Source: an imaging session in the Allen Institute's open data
# Serotonin axons in motor cortex burst when a mouse licks, and the burst fades as it drinks on

For the first half of this 22-minute session, the serotonin axons that thread through one mouse's motor cortex lit up almost every time it licked for water. Over the second half their combined burst nearly vanished: the strongest fibres weakened, and the weakest began to dim at each drop. The mouse still collected every drop and licked just as fast, and the cortical neurons lying among those axons answered as strongly as before.

The two signals differed in a second way. Serotonin is often discussed as a reward signal and motor cortex as a producer of movement. Here the serotonin axons responded well to licks that brought no water, while a set of cortical neurons responded far more strongly when water came.

## The system and the experiment

The cortex gets its serotonin from neurons in the raphe nuclei of the brainstem, whose thin axons branch widely through the forebrain. Serotonin can excite or inhibit a cortical cell, depending on the receptors it carries. Recordings at the source show that dorsal raphe serotonin neurons respond to sucrose, food and social contact, and that most fire steadily while a mouse waits for a reward (Li and colleagues, 2016). A recording at the source does not say which of these messages reaches a given patch of cortex.

In this adult male mouse, a virus aimed at the dorsal raphe put a green calcium indicator into the axons of neurons that make the serotonin transporter. Cortical neurons, probably mostly excitatory, carried a red indicator. A two-photon microscope recorded both colours about 19 times a second in a half-millimetre square of primary motor cortex, 197 µm deep, in layer 2/3. The field held 156 identified neurons. Activity is given as percentage change in brightness, background glow included. In the axons this reports calcium, not serotonin release itself, and it is estimated from patches of tissue that contain only a sample of the fibres in view.

The thirsty, head-fixed mouse worked a brain-computer interface. On each trial a water spout withdrew and a tone sounded. The brightness of one cortical cell, the conditioned neuron, then drove the spout back in eight or nine steps. If it arrived within ten seconds, the next lick released water. The mouse completed 138 trials in 22 minutes and was rewarded on all of them. From trial 20 the neuron had to supply about 3.5 times as much signal to move the spout the same distance. The mouse sat in a tube, so there was no running to measure.

## 1. Serotonin axons deliver a brief, widespread burst at the rewarded lick

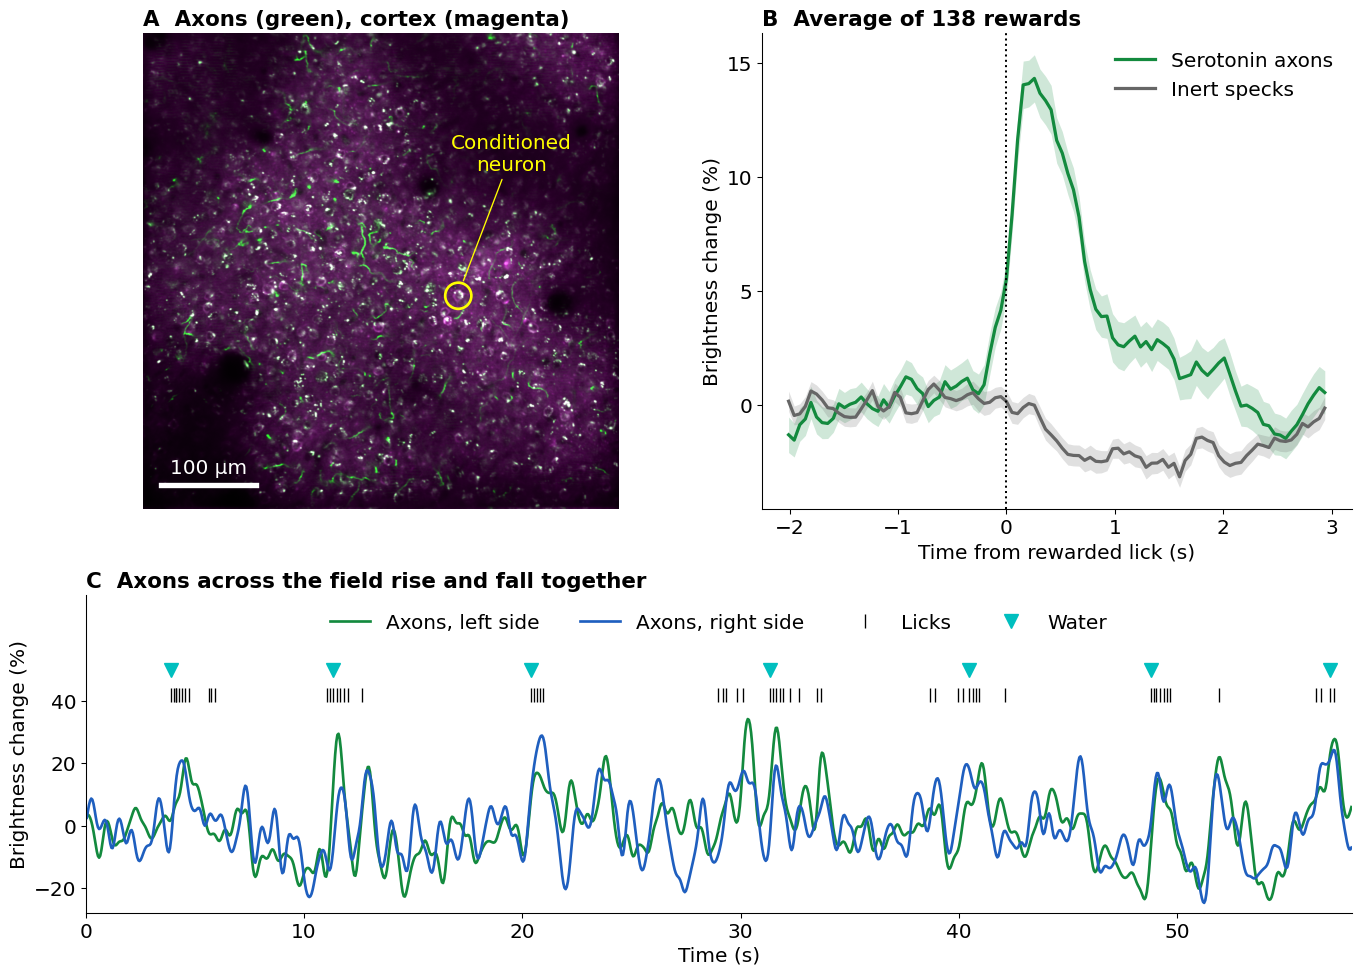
The axons run as sparse, winding threads among the cell bodies (panel A). At the lick that released water they brightened, peaking at 14% after about a quarter of a second and falling to half that by 0.7 seconds (panel B; shading in all figures is the standard error). Averaged over its main 0.6 seconds, the burst measured 12%, and it was positive on 89% of trials. Randomly shifted reward times never gave more than 2.3%.

Of 33 stretches of axon that could be followed individually, 18 clearly brightened and none clearly dimmed over the session as a whole. They differed widely: the strongest rose by 40 to 50%, while others barely responded. The axons also moved together between rewards (panel C). Those on the left and right sides of the field had a correlation of 0.54, and still about 0.4 once task events, licking and brain movement were accounted for.

Licking shifts the brain by about a micrometre, which could make a thin fibre flicker. The tissue offers a control. It is dotted with inert fluorescent specks, probably lysosomes holding the red indicator (Dana and colleagues, 2016). Only one of 120 specks clearly brightened at reward, and as a group they dimmed slightly. The axon signal also lagged brain movement by a tenth of a second, as calcium would and a focus error would not. Removing everything that varied together with brain movement, which also removes real movement-related activity, left half the burst.

The shared signal probably arises in the brainstem. Several raphe neurons may receive a common drive, and many of these stretches may be branches of a few parent axons. The fibres do not all carry one message, however. Strong responders fluctuated more closely with one another than with weak responders, and the reverse also held, as expected if they came from different raphe neurons.

## 2. The burst follows the act of licking more than the winning of water

On 41 trials the mouse let more than 0.6 seconds pass between the spout's arrival and its lick, which separates success from collection. At arrival the axons did nothing measurable (about 1% or less). At the lick they rose by 8.5%.

Water was not required either. The mouse sometimes licked too early, or returned to the spout after finishing its drop. In the first 108 trials, 101 such unrewarded bouts raised the axons by 9.8%, against 14.7% for 79 rewarded bouts that likewise began after a pause. Unrewarded bouts were shorter, and among bouts of similar length the gap narrowed to 13% against 15%. The kind of bout mattered somewhat. Premature licks gave about half the rewarded response, while return visits, which may have found leftover moisture, gave over four-fifths. Movement alone did much less. Small jolts of the brain during the spout's approach, with no tongue contact, came with a rise of only about 2%.

The burst showed no sign of grading performance. Its size had no reliable relation to how long the spout had taken to arrive. When the wait abruptly more than doubled at trial 20, the burst stayed the same: 15.6% in the ten trials before and 15.3% in the ten after.

Nor did the axons as a whole show the sustained waiting activity described in the raphe. They dipped by 2 to 3% early in the spout's approach, perhaps simply because licking had stopped. A plausible reading is that the raphe neurons serving this area are driven by the start of licking at the spout, whether through the movement, the touch or the hope of water. Water itself adds little. Since water was never withheld on a successful trial, a response to real surprise remains untested.

## 3. Cortical neurons run through a sequence whose late part comes with water

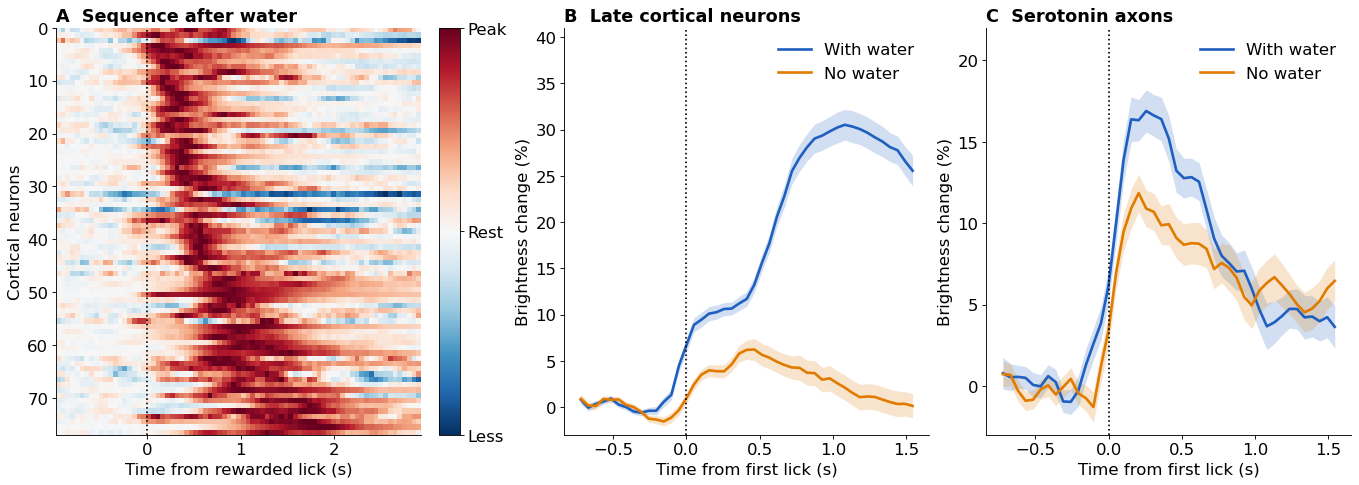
Most of the cortical population was tied to the task: 118 of 156 neurons followed the trial cycle more closely than chance allows. The main event for them was drinking. Seventy-seven neurons, half of all those recorded, peaked at or after the rewarded lick, and more than 20 others were suppressed. Only about a dozen brightened at the start of a trial. Of the neurons not clearly tied to the task, 28 were borderline and ten showed no relation at all. The signals of those ten were among the weakest, so they may be poorly seen and not truly indifferent.

The 77 neurons took turns, with peaks spread from 0.1 to 1.9 seconds after the lick. Their order was repeatable, with a rank correlation of 0.78 between alternate trials. Panel A shows one half of the trials in the order set by the other half. Individual timings and signs varied too much to be a shared glow from the surrounding tissue, and the sequence survived stricter subtraction of that glow.

Water mattered more as the sequence unfolded. In the first 0.6 seconds, licking without water evoked about 40% of the rewarded response, both in the 47 neurons that peaked early and in the 30 that peaked after 0.7 seconds. The serotonin axons gave 67% (panel C). Between 0.6 and 1 second, the late neurons surged after water but gave a fifth as much or less without it (panel B), and the early neurons about a quarter. Premature licks left the late neurons almost unmoved, while return visits gave about 40%. Most unrewarded bouts had ended by then, but among bouts of similar length the late neurons still rose by 23% with water and 9% without. Sixteen of the 30 individually preferred rewarded bouts, and none preferred unrewarded ones.

This need not mean that motor cortex computes value. Water changes what the mouth does and feels, and the sequence could follow the stages of drinking: reaching with the tongue, lapping, then swallowing. The late neurons already differed at first contact, before water could have been sensed, so the vigour of the movement or the spout's arrival also contributes. The jolts without tongue contact excited 16 cortical neurons and suppressed eight. Their pattern closely resembled that of premature licks, so many jolts may have been licks that fell short.

## 4. The average serotonin burst fades by four-fifths while the cortical response holds

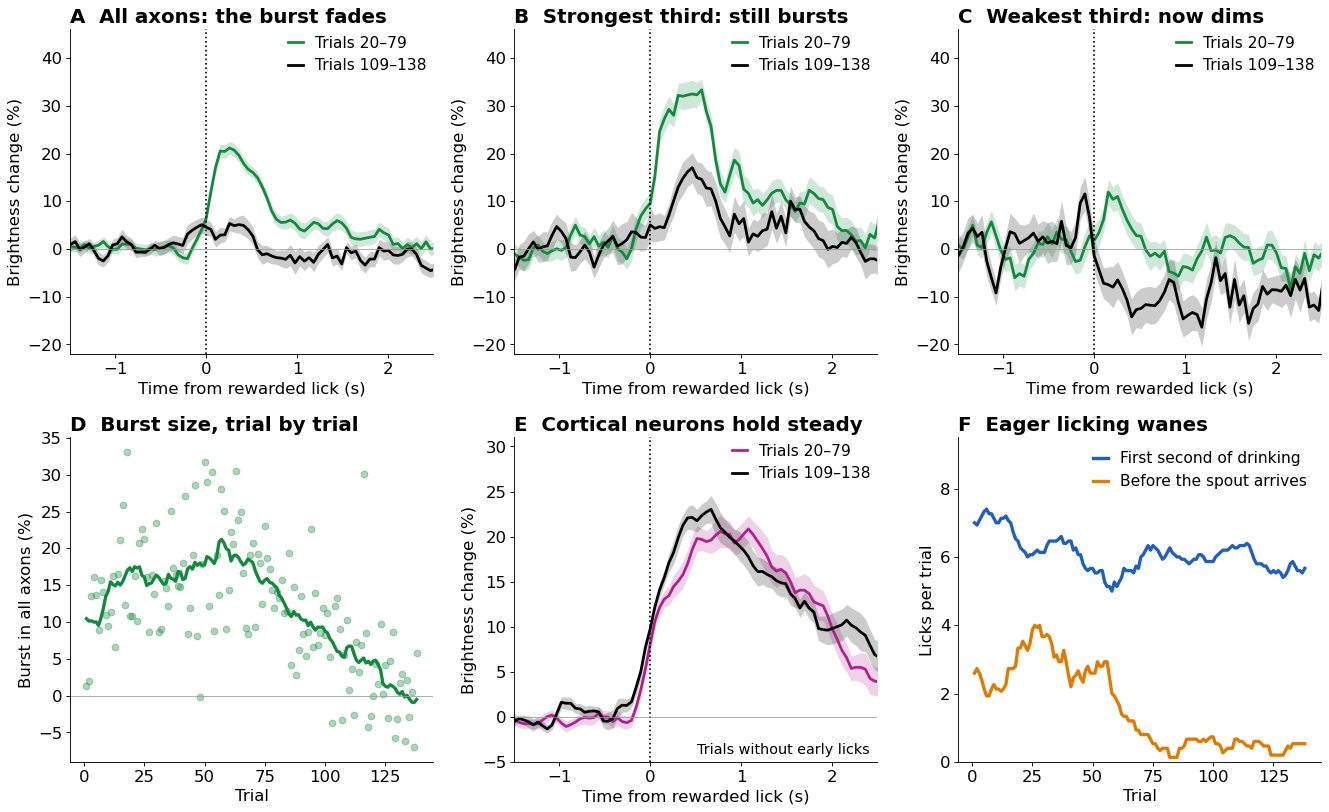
In trials 20 to 79 the burst averaged 17%. In the last 30 trials it averaged about 3% (panel A). The decline began around trial 65 and continued steadily to the end (panel D; lines are 15-trial averages). It appeared on both sides of the field and in 17 of the 18 responsive stretches of axon. The burst at unrewarded licks also fell, from 10% to 1%, although only 11 such bouts occurred late.

The small late average does not mean that the axons stopped responding. The strongest third of the stretches, ranked on separate trials, fell from 29% to 11% but still burst at the lick (panel B). The weakest third went from a 5% rise to a 10% dip, which lasted about two seconds and outlived the brain's movement (panel C). Nearly every fibre shifted downwards, until rises and dips almost cancelled. One possible cause is that licking both excites and inhibits raphe neurons, and that the excitation wanes.

The cortical neurons that peaked during drinking kept their response. On trials with no licking just before the reward, it averaged about 16% over the two seconds after water, both earlier and late (panel E). On those same trials the serotonin burst fell from 16% to under 2%. Drinking itself barely changed, with 6.0 licks in the first second earlier and 5.9 late.

What changed in the mouse was its eagerness. It licked before the spout arrived on 63% of the earlier trials and 20% of the late ones (panel F shows the lick counts). Its typical delay in collecting water grew from 0.20 to 0.66 seconds. Slow collection does not itself explain the fade, because on promptly collected trials alone the burst still fell from 20% to 4%.

A failing recording is an unlikely explanation. The axons lost only about 12% of their average brightness over the session, and stretches that kept their brightness lost just as much response. Shared fluctuations away from licking shrank only from 5.3% to 4.6%. The burst had already nearly halved in trials 80 to 108, when lick-related brain movement was at its largest.

The best guess is that thirst sets the strength of the burst. In the striatum, serotonin release during consumption depends on how much the animal currently wants the reward (Spring and Nautiyal, 2024). A burst that marks the act of licking, scaled by wanting, would fit both this finding and the second one. The match with behaviour is imperfect, however: premature licking had reached its floor by trial 80, while the burst went on falling. Satiety, habituation, falling arousal and exposure to the laser all advance with time, and one session cannot separate them.

The fade does suggest that the cortical drinking response does not need a full serotonin burst to drive it. Single trials agree. Once slow trends were set aside, a larger burst did not go with a larger response in the 77 neurons (correlation 0.04), with at most a weak link in the early ones (below 0.2).

## 5. The conditioned neuron helped, but was under little pressure to learn

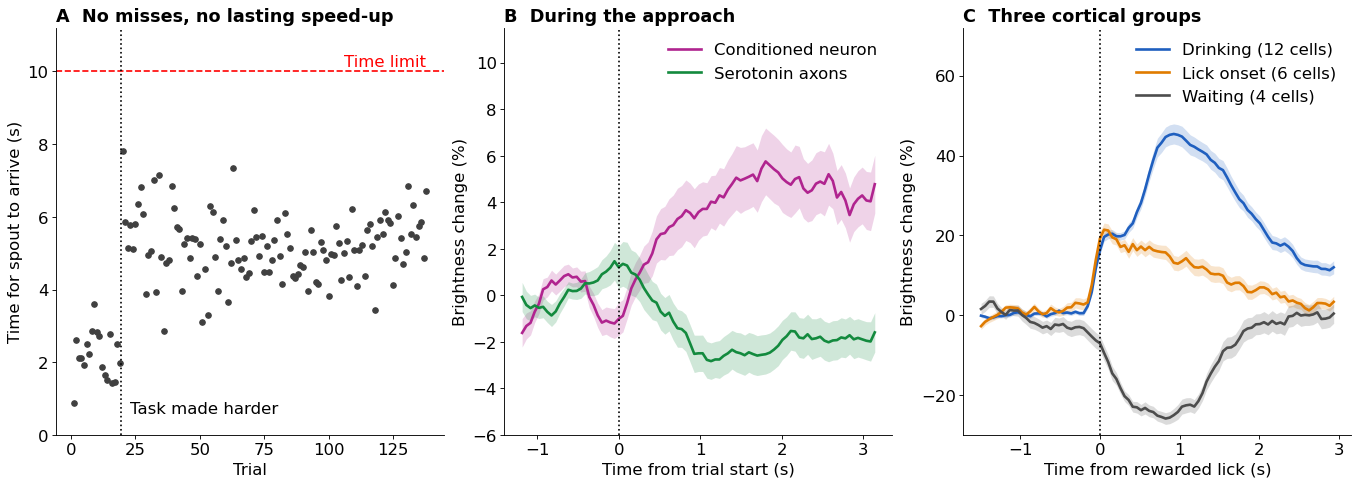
In other mice on this task, the conditioned neuron typically raises its activity within tens of trials and moves the spout in brief bursts (Daie and colleagues, 2026 preprint). This session was different, and the perfect score is misleading. The threshold for moving the spout lay below the neuron's resting brightness, and the signal exceeded it 83% of the time. The spout therefore crept forward almost regardless. Even on the harder setting, the neuron's between-trial signal would have delivered it in about 6.4 seconds, well inside the limit.

The typical approach took 2.1 seconds on the easy setting and 5.2 seconds on the hard one (panel A). It shortened from 5.8 seconds just after the change to 4.9 in mid-session, then slipped back to 5.5 in the last 30 trials. The neuron did contribute. It brightened by about 4% during the approach (panel B), while the tissue around it did not, and its preference for the approach over the pause between trials was among the most consistent of the 156 cells. Its large calcium events came about five times a minute during approaches and 1.4 times a minute otherwise. Yet 63% of the hard trials were completed without a single large event.

Evidence that this preference was learned is weak, though the passing speed-up leaves room for modest learning. The raw signal driving the spout was higher after the task became harder. But once movement and background were removed, the neuron's increase was not statistically reliable, and 29 other cells increased more.

The serotonin axons showed no sign of coaching it. They did not respond to its 68 large events (−0.3%), and the size of one trial's burst did not predict the neuron's activity on the next (correlation 0.00). The probable reason for so little learning is that there was little to gain: a large event shortened a typical wait by about half a second and never decided whether water came. This session therefore says little about what serotonin does when a mouse must really learn.

## 6. Small groups of neurons act together and relate to serotonin in opposite ways

Once task events, licking and movement were accounted for, the average pair of cortical neurons was almost independent, with a correlation of 0.005. Against that background eight small groups stood out in the first half of the session. Two of them held up poorly in the second half. Three that persisted had especially clear roles (panel C of the last figure).

A drinking group of 12 neurons, nearly all late members of the sequence, peaked about a second after water. Its members had an average correlation of 0.20 with one another. A lick-onset group of six peaked as the tongue reached the spout (0.11). A waiting group of four was the most tightly bound (0.27). It brightened by 15% when a trial began and dropped by about 22% during drinking. Unrewarded licks suppressed it too.

The drinking and lick-onset groups both rose at reward, yet their moment-to-moment fluctuations were weakly opposed (about −0.2). None of the three groups was a local clump, although two of the others were somewhat clustered. Members of the three lay 230 to 300 µm apart on average, against 220 µm for any two cells. The conditioned neuron belonged to no group, and its strongest correlation with another cell was 0.10.

The leftover fluctuations of the serotonin axons were weakly but reliably related to 36 neurons, where about two would be expected by chance. Twenty-two rose with the axons and 14 fell. The lick-onset cells were on the positive side (average correlation 0.13) and the waiting cells on the negative side (−0.12). The drinking group, despite its large reward response, was barely related.

Different serotonin receptors on different cells could produce these opposite signs. A simpler guess is that the raphe and the cortex both follow the same switch between holding still and starting to act, including licks that went unrecorded in the second between trials. Shared long-range inputs would also explain why group members are scattered, and local inhibition could make the groups compete.

## What this adds up to

In this one mouse, layer 2/3 of motor cortex carried a detailed and durable account of waiting, licking and drinking, divided among intermingled cells. Its serotonin input carried something more changeable. Early in the session it was a widespread pulse at the start of licking. Once the animal had drunk more than a hundred drops, it was a weaker pulse in some fibres and a dip in others. If thirst is the cause, giving water before a session should weaken the pulse from the first trial while leaving the cortical sequence intact.

